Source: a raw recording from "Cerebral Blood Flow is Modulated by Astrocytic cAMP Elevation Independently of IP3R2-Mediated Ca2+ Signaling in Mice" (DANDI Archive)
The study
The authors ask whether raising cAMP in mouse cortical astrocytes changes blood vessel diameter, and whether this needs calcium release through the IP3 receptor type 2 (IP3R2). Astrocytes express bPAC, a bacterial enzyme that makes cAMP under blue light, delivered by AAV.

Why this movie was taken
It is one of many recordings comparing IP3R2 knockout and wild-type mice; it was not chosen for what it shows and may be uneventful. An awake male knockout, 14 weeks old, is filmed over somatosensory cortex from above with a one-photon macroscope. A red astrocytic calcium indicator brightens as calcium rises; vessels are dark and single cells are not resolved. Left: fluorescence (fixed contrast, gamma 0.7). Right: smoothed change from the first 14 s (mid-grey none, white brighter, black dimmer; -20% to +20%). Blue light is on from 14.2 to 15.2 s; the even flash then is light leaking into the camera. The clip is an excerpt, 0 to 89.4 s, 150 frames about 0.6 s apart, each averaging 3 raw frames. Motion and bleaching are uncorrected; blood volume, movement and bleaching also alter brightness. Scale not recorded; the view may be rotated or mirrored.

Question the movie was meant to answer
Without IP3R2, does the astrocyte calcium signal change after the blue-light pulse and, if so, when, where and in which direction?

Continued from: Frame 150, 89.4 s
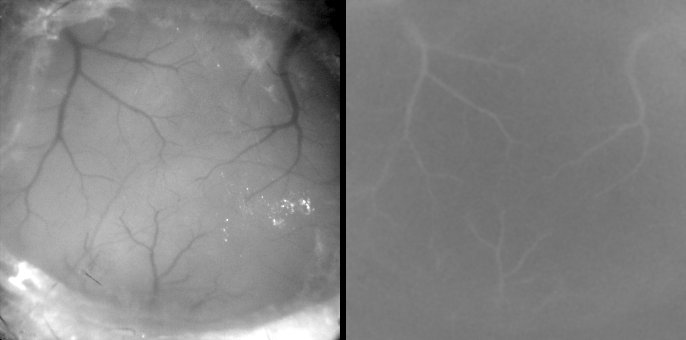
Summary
Cortical astrocytes wrap vessels and contact synapses, so their calcium can link neuronal activity to vessel tone. These cells lack IP3R2, their main IP3-gated calcium release channel; bPAC should still make cAMP under blue light, though neither is visible here. Before the pulse (0 to 13.8 s) no calcium event stood out, while the vessels swung slightly between lighter and darker and the tissue by about 1%. Light leak hid most of the calcium signal from 14.4 to 15.0 s. The cortex was then clearly brighter at 15.6 s, peaked at about 16.2 to 16.8 s (8 to 9% around the first vessel tree, 4% near the right-hand tree), fell below half of that by 19.8 s and was near baseline by 22.8 s. The vessels were light at 15.6 s but dark around 18.0 s, so blood changes overlap this response without explaining its size. By about 26 to 29 s the cortex had settled 2 to 3% below baseline, deepening to 4 to 5% at 85.2 s. No second separate calcium event appeared. All three vessel trees repeatedly lightened, including at 32.4, 35.4, 40.2, 43.2, 61.8, 73.8 and 88.8 to 89.4 s, probably from lower surface blood volume. Small brain movements accompanied the lightening that began at 60.6 and 87.6 s.

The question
The movie answers this partly. Without IP3R2, the astrocyte indicator signal rose soon after the pulse: it was up at 15.6 s, had grown by 16.2 s in the dark, and was largely gone by 22.8 s. The rise was broad, strongest around and below the first vessel tree, and timed alike across the cortex, with no focus or wave. Growth after light-off argues against light leak and simple fading of a photoactivated indicator, which lasts under a second in R-GECO1 (PMC3586699). Vessel swings of similar size before the pulse came with only about 1% of tissue brightening, so blood volume is probably a minor part. A second recording from this mouse and one each from two other knockouts show a similar brief rise, and one wild-type recording a smaller one, so it is repeatable and does not require IP3R2. This still does not prove a cAMP-driven calcium rise: no recording without bPAC was available, and a direct effect of light on indicator or vessels, or an arousal response to the flash, could contribute. The later dimming is not secure evidence of a calcium fall. These few recordings cannot show whether knockout and wild type differ.

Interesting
1. The early rise was graded, strongest near the first tree. Other recordings, from different mice, show their strongest rise on the same side of the camera view, so off-centre blue light is a likely cause; more bPAC there or different calcium handling remain possible. I am sure of the pattern, fairly confident about light. Mapping bPAC expression and light dose, then repeating the pulse with a haemoglobin-corrected signal and no-bPAC controls, would test this.

2. The vessel trees swung largely in step, every 3 to 5 seconds at about 32 to 43 s, and more loosely at about 47 to 60 s; after 61.8 s the right-hand tree returned more slowly than the first. This could reflect shared arousal-linked changes with some local differences in vessel tone. Confidence is moderate, since movement and undersampled breathing or heartbeat may contribute. Faster vessel-diameter imaging with pupil and motion tracking, with and without light, would test it.

3. The centre stayed dim while the vessels reversed, reaching most of its offset within about 15 s of the pulse and then deepening only slowly. The tissue showed no downward drift before the pulse, so steady bleaching explains the first drop poorly. This could mean more capillary blood or lower resting calcium. My confidence in either cause is low. Longer unstimulated recordings and a calcium-insensitive reference fluorophore would separate these.

